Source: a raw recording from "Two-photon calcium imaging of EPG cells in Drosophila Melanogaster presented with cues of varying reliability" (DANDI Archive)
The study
The authors image EPG neurons, the head-direction (compass) cells of the Drosophila central complex, to ask how cue reliability shapes the head-direction signal and how cues are combined and learned. Head-fixed flies walk on an air-supported ball with a stripe on a 360-degree LED panorama and/or wind as cues.

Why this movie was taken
It is one of many recordings, from different flies, with a closed-loop stripe (moving with the fly's turns) whose contrast changes every 200 s. Adult female, fly 11, 60D05/GCaMP7f; brightness reports calcium, a proxy for activity. The protocerebral bridge runs across the frame; each half maps the full circle of directions. Top: fluorescence, mean of 12 planes. Bottom: rise above each pixel's 20th percentile in this clip, more smoothed; leftover brain movement also shows there. Bright stripe until 19.8 s, then darkness to 59.46 s; 183 frames, about 0.33 s apart, each averaging 3 volumes. Ball heading: little turning at about 16.5-22.5 s, fast turning at about 39-43.5 s, about 1257 degrees net in one direction by 58.5 s. Rigid motion correction, fixed contrast, scale unrecorded; view rotated, possibly mirrored. The clip was not chosen for its content.

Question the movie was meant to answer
Where in the bridge is activity, and do its position, extent or brightness change as the fly turns or when the stripe is removed?

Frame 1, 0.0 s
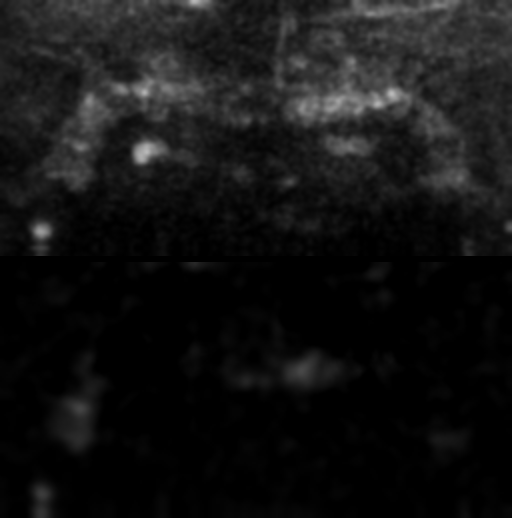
EPG neurons are the fly's compass cells. Each has dendrites in one wedge of the ellipsoid body and sends an axon to one glomerulus of the protocerebral bridge. In other work, local excitation and broad inhibition, partly through Δ7 neurons in the bridge, keep a single activity bump in the ellipsoid body. Because each bridge half repeats the map, that bump appears in the bridge as two (PMC9477501). PEN neurons shift it as the fly turns, and visual ring neurons anchor it to cues. Removing the stripe here tests how well self-motion and recurrent activity alone sustain the compass.

At this moment the stripe is bright, and the EPG axons show a weak but paired signal. GCaMP7f fluorescence outlines the whole arched bridge, but much of this is probably resting signal and uneven expression. The rise above baseline is strongest in the medial glomeruli of one half and the lateral arm of the other, as expected for matching directions in two maps running the same way. Fainter rises just across the midline and at the opposite lateral tip may be the bump's flank wrapping around the circular map. The two bright structures close under the arch are probably neurites or somata with mostly resting signal. The round far-lateral spot shows a rise of its own beside the active lateral arm, so it could be the soma of an active EPG neuron. One frame cannot show whether the bump follows turning.

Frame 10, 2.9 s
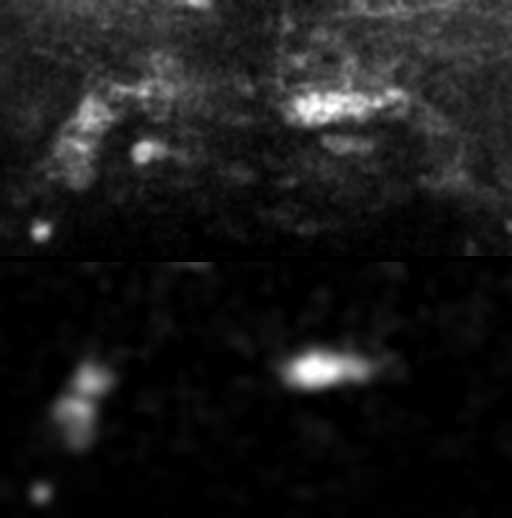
The EPG population has strengthened its bump while moving it only slightly along the map. Activity rises in both bridge copies together by 0.7-1.0 s, sags by 2.0 s and recovers to its brightest at 2.9 s. Because the two copies rise and fall together while the bright neurite below the arch stays fairly steady, a shared change in EPG firing is more likely than a focus shift. In other work faster forward walking goes with a stronger bump (PMC5440168). The stripe was bright throughout, so locomotion or arousal may drive this, but walking speed is not shown.

The faint flanks across the midline and at the opposite tip fade, as expected if stronger EPG drive recruits inhibition of other directions. Activity spreads slightly up the lateral arm in one half and away from the midline in the other. This is the same direction along both maps, so it is a real shift of the signal, perhaps 10-20°, and it supports the wrap-around reading. The ball turned about 44° by 3.0 s, mostly after 1.5 s, so the bump has followed only part of the turn so far.

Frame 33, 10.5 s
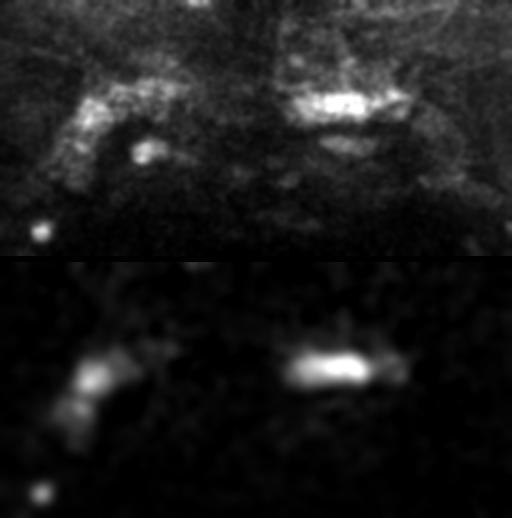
The EPG bump moves back and forth along the compass map, and its two bridge copies move together. By 4.2-4.6 s activity strengthens and spreads away from the midline in one half and up the lateral arm toward the midline in the other. By 5.6 s both copies have stepped back and dimmed, and apart from a brief advance at 7.5 s they stay near there through 9.1 s. At 10.1-10.5 s they have shifted the first way again and brightened, with a faint flank further along each half.

The matched direction fits one heading signal shifting by roughly a glomerulus, about 45° if eight glomeruli span the circle, rather than tissue movement, since the neurites and somata hold still. The first excursion follows the fly: the ball turned nearly 60° between 3.0 and 4.5 s and about as far back by 6.0 s, so PEN input and the stripe could both have moved the bump. The later one does not match net turning, which was only about 10° between 9.0 and 10.5 s; the bump may have wandered, or the fly may have made a quick turn and return. Brightness rises with both shifts, as in work linking bump amplitude to movement, though uneven expression could contribute. The wider bump at 10.5 s may partly be lingering calcium signal behind a moving peak.

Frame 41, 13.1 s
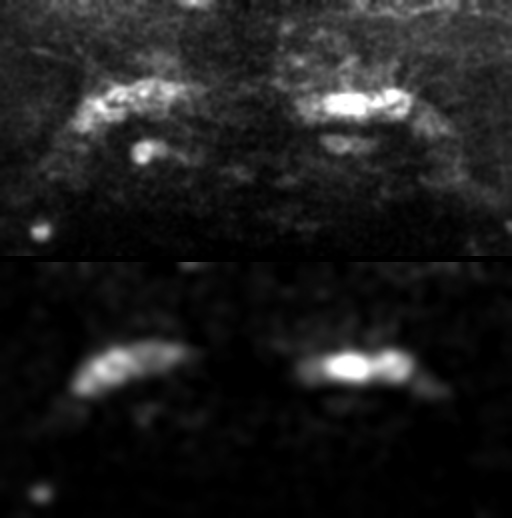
The EPG bump first steps back, then travels further along the compass map than in the earlier excursions. By 10.8 s both copies dim and lose their leading flanks, and they are still back at 11.4 s. From 11.8 s they advance together, fastest after 12.1 s. In one half the most medial glomeruli fade as the next ones away from the midline brighten, with a faint flank reaching the lateral arm by 13.1 s. In the other half the lower lateral arm falls almost to baseline as activity climbs toward the midline.

Losing signal behind while gaining it ahead is a handover between neighbouring EPG neurons, not just a brighter or wider bump. The bump moves about 75° in 2 s, more than one glomerulus, yet the ball turned only about 13° between 10.5 and 13.5 s. A slow turn therefore does not explain it. The bump has shifted relative to the fly's heading, and to the closed-loop stripe, or it is settling after lagging the earlier turns; a quick turn and return between heading samples would not explain a shift that lasts. The quick retreat at 10.8 s, with the trailing glomeruli still active, makes lingering calcium a weaker explanation for the width at 10.5 s.

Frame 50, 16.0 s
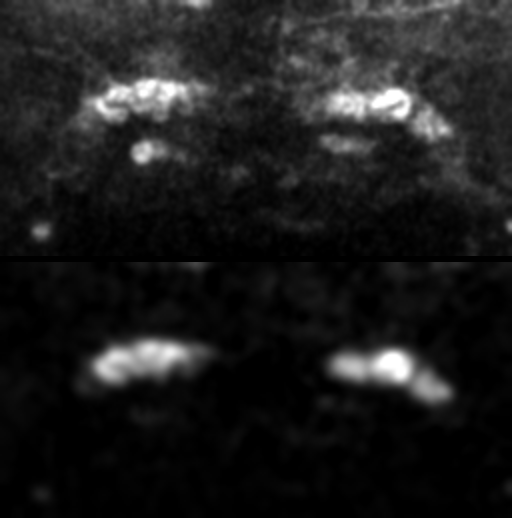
The EPG bump slips back briefly, then moves on to its furthest position so far as the fly turns. By 14.0 s both copies have retreated: the most medial active glomerulus in one half regains signal while its lateral flank fades, and the lower lateral arm of the other half brightens again. From 14.4 s both advance. In the first half, two neighbouring glomeruli are about equally active at 15.0 s, and by 16.0 s the more lateral one leads, with the lateral arm now clearly recruited and the trailing medial glomerulus near baseline. The other copy moves toward the midline in step.

The bump passes through a shared state and stays about three glomeruli wide, as expected if recurrent excitation and inhibition preserve its shape while PEN input shifts it. It covers about 65° from 14.0 to 16.0 s while the ball turns at roughly 20-30° per second, so a slow turn, with the stripe agreeing, accounts for this advance. The far-lateral spot beside the trailing glomeruli also loses its rise as they quieten, so it may be the soma of a trailing EPG neuron; residual drift is an unlikely cause, since the neurite under the arch keeps its place.

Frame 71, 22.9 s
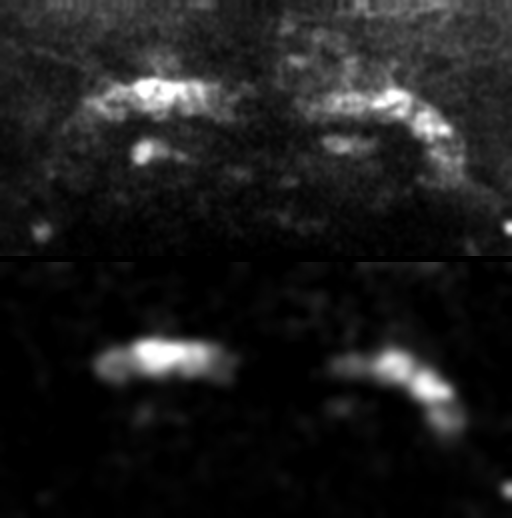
The EPG bump weakens while the fly turns little, then survives loss of the stripe and moves on in the dark. After a small advance by 17.0 s, both bridge copies dim steadily to 19.6 s, with little further shift. This precedes darkness at 19.8 s, so losing the stripe cannot have started it. Low locomotor drive is more likely, which fits the earlier link between bump amplitude and movement.

At 20.6 s, in the dark, both copies are still dim but localised. They have stepped back by about half a glomerulus, and the trailing medial glomerulus regains signal. The ball barely turned, so this is probably drift. Recurrent excitation and inhibition probably hold the bump without the stripe.

Activity recovers slightly by 21.6 s, then doubles by 22.2 s as the bump moves forward, and by 22.9 s the lateral arm takes the lead in one half and the other copy moves toward the midline. The bump has advanced by about a glomerulus, but the ball turned only about 4° between 21.0 and 22.5 s and 16° more by 24.0 s. Renewed walking could raise the activity, but net turning cannot account for most of the shift, so the bump has probably drifted or over-responded to small turns. Brightness now matches that under the stripe, so darkness alone has not weakened the bump.

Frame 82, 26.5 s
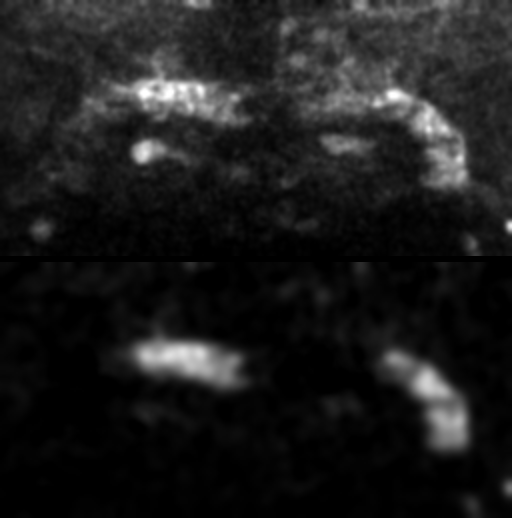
The EPG bump keeps moving in darkness: on, back, then on again, without breaking up. By 23.8 s both bridge copies have advanced: one reaches further toward the midline, the other fills the lower lateral arm and loses signal nearer the midline. From 24.2 to 25.2 s they retreat by about a glomerulus, and the trailing glomeruli of both halves brighten again. Between 25.2 and 25.8 s they swing forward by more than a glomerulus, and by 26.5 s activity spreads toward the midline in one half and down the lateral arm in the other, slightly beyond the earlier limit.

The forward swing, very roughly 90° per second at its fastest, fits a turn relayed by PEN neurons: the ball turned 56° onward between 25.5 and 27.0 s. The retreat has no such match, since the ball changed by only about 2° between 24.0 and 25.5 s, so it was drift or a quick turn and return. The copies stay matched and about three to four glomeruli wide, so recurrent connections probably still confine the bump without the stripe. It dims as it swings forward despite the fast shift, so position-dependent expression may explain some brightness changes earlier linked to movement.

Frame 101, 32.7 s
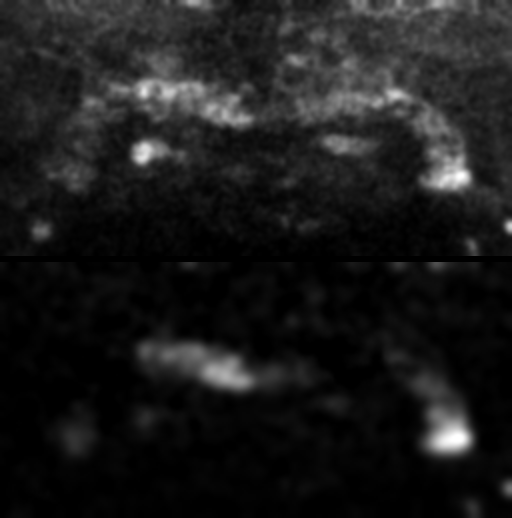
The EPG bump rocks in darkness, then swings quickly on toward the circular map's wrap point. From 26.5 to 31.7 s both bridge copies move together over about a glomerulus. Activity is furthest forward, in the lower lateral arm of one half, at 27.1-27.4 s, falls back by 28.7 s and is furthest back at 31.0 s. The recurrent network thus holds a localised bump without a cue, but it follows the fly only partly: the ball turned back about 133° between 27.0 and 31.5 s while the bump went back about 50°.

Between 31.7 and 32.7 s the bump moves forward again. The peak in one half jumps to the most medial glomeruli and the other copy concentrates at the lateral tip. Faint rises now appear just across the midline and at the opposite lateral tip, as expected if the leading flank re-enters the far end of each map, strengthening the wrap-around reading. The ball turned 144° the same way between 31.5 and 33.0 s, so PEN input probably drove this shift of about a glomerulus in a second, again smaller than the turn. Lingering calcium may explain the trailing signal beside the medial peak. The lateral tip brightens far more than its partner, so uneven expression or sampling probably affects apparent amplitude.

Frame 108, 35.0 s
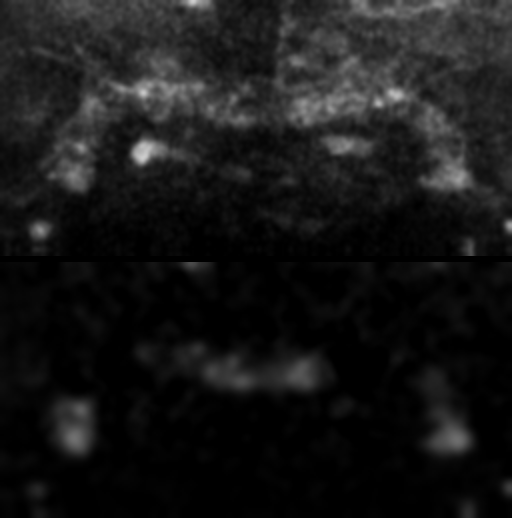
The EPG bump crosses the circular map's wrap point in darkness, so each bridge half now carries its two flanks at opposite ends. Between 32.7 and 34.0 s the medial peak in one half fades while that half's lateral tip brightens; in the other, the lateral tip dims as the medial glomeruli across the midline light up. The ends of each map represent neighbouring directions, so the four active patches probably form one bump in the ellipsoid body, not competing headings. A brain tilt would not readily give this crossed exchange, and the neurites below stay fairly steady.

The handover continues the forward swing seen earlier. The ball turned about 29° between 33.0 and 34.5 s, close to the bump's shift, so a PEN-relayed turn is likely. From 34.3 to 35.0 s the bump stays straddled and dims slightly as the ball stops turning. Peak brightness also falls as activity is shared among more glomeruli, and a reduced drive cannot be separated from uneven expression.

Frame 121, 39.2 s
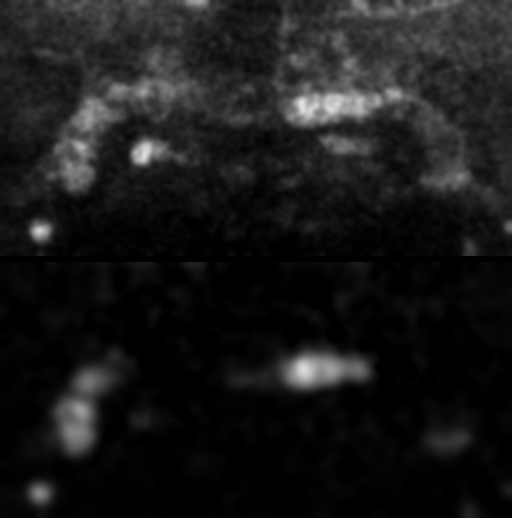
The EPG bump dims at the wrap point, slips back slightly, then continues forward and comes out of its split state as two compact, brighter copies, still in darkness. Between 35.0 and 36.3 s some signal returns to the trailing glomeruli, away from the midline in one half and up the lateral arm in the other, while the main patches weaken. At 36.9-37.2 s a faint rise spans nearly the whole arch. Outgoing and incoming neurons are probably active together, with slow calcium decay or briefly weaker inhibition adding to the breadth, though slight tissue movement could contribute.

From 37.9 s the first half loses its medial signal as its lateral arm fills upward; the other loses its lateral tip as its medial glomeruli take over. This carries the bump on in the direction in which it entered the wrap, by nearly two glomeruli in about 3 s. The ball turned 90° between 36.0 and 39.0 s, a close match, so PEN input probably drove it. The strongest brightening, 38.6 to 39.2 s, meets the start of recorded fast turning, consistent with locomotor drive. Fading flanks suggest that recurrent inhibition sharpens the bump again without the stripe.

The bump has now gone once around the map since 0.0 s. The net ball rotation is almost the same, although matched, excess and missing movements have all contributed.

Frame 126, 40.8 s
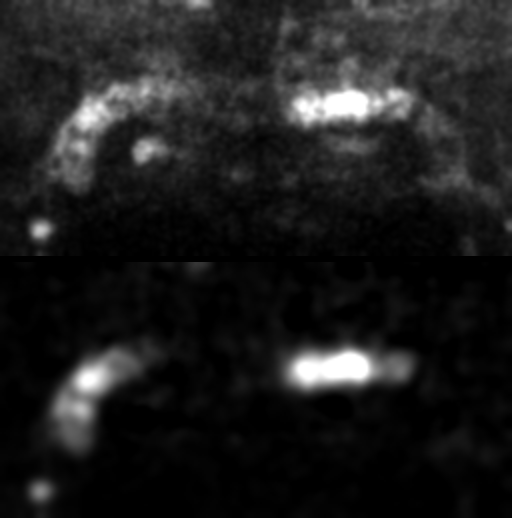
The EPG bump falters, then surges and advances as the fly turns fast in darkness. From 39.2 to 39.9 s both bridge copies dim and slip back: signal returns at the lateral tip of one half and just across the midline in the other. This weakens the previous note's link between the 39.2 s brightening and turning onset.

From 40.2 s the bump moves forward again, and by 40.5 s it has brightened sharply. By 40.8 s one copy spreads away from the midline while the other's peak climbs the lateral arm, and the wrap-around flanks fade. This is about one and a half glomeruli in a second, probably PEN self-motion input pushing the ring while inhibition suppresses other directions. The bump still lags the fly: including the slip, it gained little more than 20° from 39.2 to 40.5 s, while the ball turned 117° between 39.0 and 40.5 s.

One copy is now at its brightest so far and the total rise matches the strongest seen earlier, without a stripe, so turning drive probably outweighs any loss from cue removal. The neurites below the arch dim at 40.8 s, so slight tissue movement may contribute, but a general brightness gain is unlikely. Medial glomeruli stay bright behind the leading edge, perhaps from lingering calcium.

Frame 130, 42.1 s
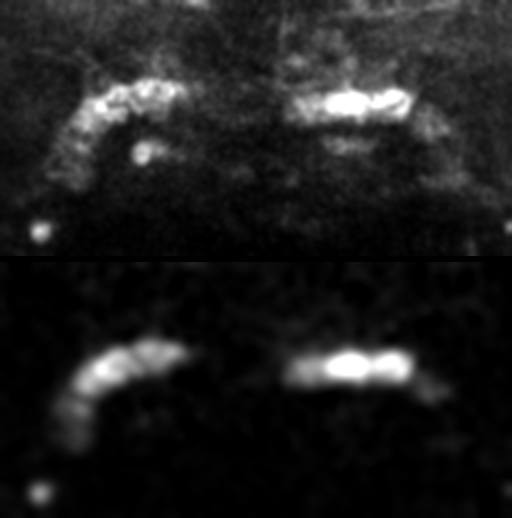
The EPG bump hesitates, then advances by roughly a glomerulus while the fly turns fast in the dark. From 40.8 to 41.5 s both bridge copies barely shift and their peaks dim slightly. By 42.1 s one copy has lost much of its medial signal as the next glomeruli away from the midline brighten and a faint flank enters the lateral arm. The other copy drains from its lower lateral arm and fills toward the midline.

This matched handover fits PEN self-motion input driving EPG neurons ahead while inhibition quiets those behind. Most of the shift takes about 0.6 s, roughly 55° per second. The ball averaged about 120° per second, turning 179° between 40.5 and 42.0 s while the bump covered about 60°, so the compass is integrating only part of this turn without the stripe. The bump stays bright but broad, perhaps because calcium signal blurs a moving peak. The medial glomeruli stayed bright until 41.5 s, so their signal at 40.8 s was probably continuing activity more than lingering calcium.

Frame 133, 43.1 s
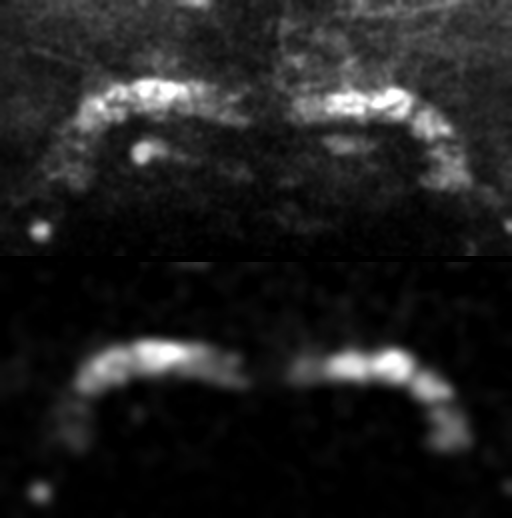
The EPG bump pauses briefly, then surges ahead in the dark during the fastest recorded turning. At 42.5 s both bridge copies hold their place and dim. They edge forward by 42.8 s, and by 43.1 s one copy fills its lateral arm down to the tip while the other reaches almost to the midline. The bump's centre advances by about one and a half glomeruli from 42.5 s, while its leading flanks recruit further ones, mostly within the last 0.3 s.

PEN self-motion input probably recruits EPG neurons ahead faster than those behind go quiet: the medial glomeruli of the first half and the upper lateral arm of the other stay active. Slow calcium decay and averaging three volumes could make a fast, narrow bump look this wide, so weaker inhibition need not be involved. The ball averages about 180° per second here, near the speed at which a model of this circuit stops keeping up (PMC5440168), and the bump again covers less than the turn.

The first copy's peak dims as activity spreads, but the other's brightens, so overall drive has not clearly fallen. The neurites below dim with the bump at 42.5 s and recover by 43.1 s, so tissue movement contributes to the dip, but it would not move both copies forward.

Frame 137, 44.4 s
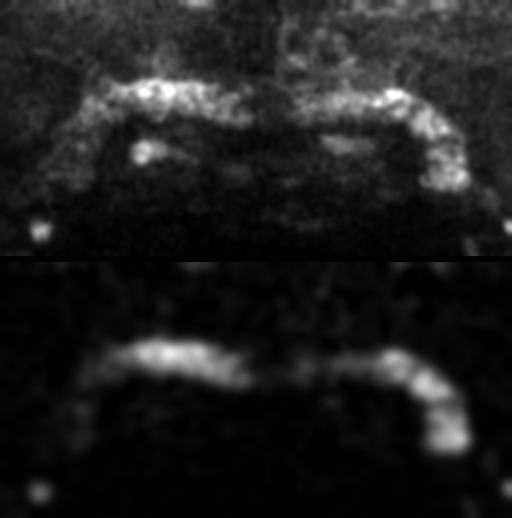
The EPG bump completes its advance in the dark, then slows and weakens as the fast turning ends. Most of the handover is done by 43.5 s: one copy loses medial signal as its lateral arm fills to the tip, while the other quiets its upper lateral arm and spreads toward the midline. PEN self-motion input probably drove the shift. The trailing signal roughly halves in about 0.3 s, which supports calcium decay and frame averaging having widened the bump at 43.1 s.

At 43.8 s trailing glomeruli regain a little signal, then fade, and by 44.4 s the lateral arm clearly leads. The bump has moved about one and a half glomeruli. It spans about three in one half but five or so in the other, its broadest state so far, yet the recurrent network keeps it in one region without the stripe. Since 39.0 s the ball has turned about 580° and the bump a little over 200°. The shortfall grew in each successive stretch of the fast turn, and the bump never jumped by more than about 50° between frames, so incomplete integration is more likely than a whole lap missed between frames.

Both copies dim from 43.8 to 44.4 s, just after fast turning ends near 43.5 s, while the neurites below hold fairly steady. Falling locomotor drive is likely, though position-dependent expression may contribute. Very faint rises at the opposite ends could be the leading flank starting to wrap or residual trailing signal.

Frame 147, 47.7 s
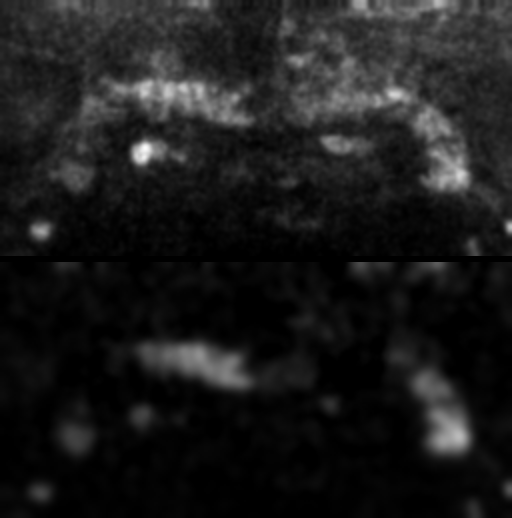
The EPG bump edges toward the circular map's wrap point in darkness, slips back, then advances again as it weakens. From 44.4 to 45.4 s one copy drains from its upper lateral arm and concentrates at the lateral tip, while the other leaves its lateral shoulder and settles toward the midline. By 46.1 s both have stepped back by a fraction of a glomerulus. They stay there, dimming, until 47.0 s, and by 47.7 s have moved forward again.

The opposite lateral tip brightens with each advance and fades with the retreat, which favours the bump's leading flank re-entering the map over the residual trailing signal considered at 44.4 s. The faint rise just across the midline at 47.7 s fits too, though a brightening neurite allows slight tissue movement.

With fast turning over, the small steps probably reflect slow turns relayed by PEN neurons or drift without a cue. Lower locomotor drive could explain the dimming, while recurrent connections keep the bump compact.

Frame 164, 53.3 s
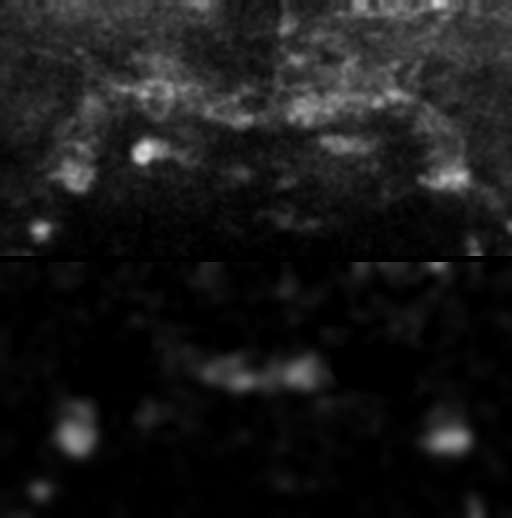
The EPG bump hovers, then crosses the circular map's wrap point in darkness, in the same direction as the crossing near 33-34 s. From 47.7 to 49.7 s both bridge copies stay almost in place and the leading lateral tip fades a little. By 50.6 s they advance, then slip back by less than half a glomerulus at 51.3-51.6 s. By 52.3 s trailing activity drains from both copies, and by 53.3 s the most medial glomeruli across the midline and the opposite lateral tip light up strongly. This confirms that the earlier faint rises there were the bump's leading flank.

The four patches are therefore probably one straddling bump, dimmer at its peaks partly because activity is shared. The late shift, about a glomerulus in 1-2 s, comes as the ball turns roughly 40° the same way between 51.0 and 54.0 s, so a slow turn relayed by PEN neurons is likely.

The bump last sat like this at about 34 s, so it has made one full lap since then and is nearing the end of its second lap of the clip. The ball has turned about 1030° since 0.0 s, against roughly 680° for the bump. Nearly all of that gap opened during the fast turn at 39-43.5 s, when self-motion was under-integrated.

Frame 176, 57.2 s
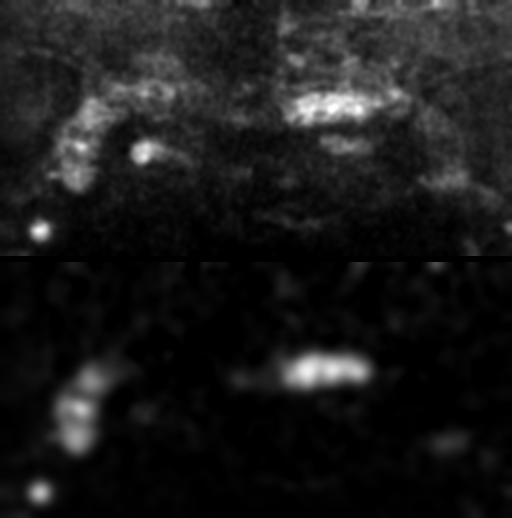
The EPG bump leaves the circular map's wrap point in the same direction as its crossing, and re-forms as two compact, bright copies in darkness. Little moves until 53.9 s. By 55.9 s, the medial glomeruli across the midline strengthen and the opposite lateral arm fills upward, while the trailing lateral tip and its medial partner fade. The ball turned about 44° between 54.0 and 55.5 s, much as the bump did, so PEN input probably drove this step. At 56.5 s both copies slip back and the trailing patches regain signal, although the ball did not turn back. By 57.2 s activity spreads over about three glomeruli in one half and reaches the shoulder in the other.

The last surge begins as the ball starts to turn again, with inhibition probably clearing the old flanks. The neurites below the arch barely change, so a general brightness gain is unlikely. Brightness also peaked near this position at 40.5-40.8 s, so uneven expression may add to locomotor drive. The slip, too, repeats one seen at 39.9 s at the same place on the map, which hints at a position where the bump tends to stick.

The bump has now completed about one lap since 40.2 s and two since the start, while the ball has turned about 600° and 1100° over those times.

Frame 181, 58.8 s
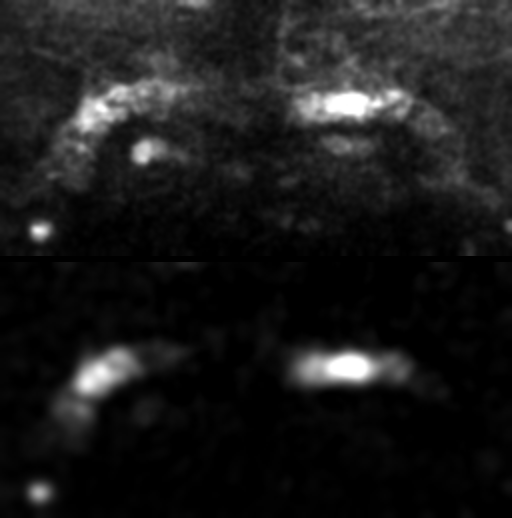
The EPG bump advances steadily by about one glomerulus in darkness, without the backward slips seen in most earlier moves. By 57.5 s both bridge copies brighten, and by 57.8 s the last traces at the opposite lateral tip and across the midline have nearly gone. One copy's peak then moves away from the midline, with the next glomeruli recruited from 58.2 s. The other climbs onto the shoulder as its lower lateral arm drains, mostly from 58.2 to 58.8 s.

The bump covers about 50° in 1.6 s, but the ball turned 158° between 57.0 and 58.5 s, so PEN input probably moves it only part of the way. As in the faster turning at 40-43 s, the compass under-reads a fast turn in the dark, and this time no missed lap could explain the gap. The leading flank appears before the trailing signal fades, as expected if excitation moves ahead while inhibition and slow calcium decay clear the rear.

The bump now sits near its 41.8 s position, one lap later, and near its 12.4 s position under the stripe, two laps earlier. It was slightly dimmer there under the stripe, so uneven expression alone cannot explain today's brightness. After 39 s without a visual cue, the recurrent network still holds one compact, movable signal, though it no longer agrees with the fly's accumulated rotation.

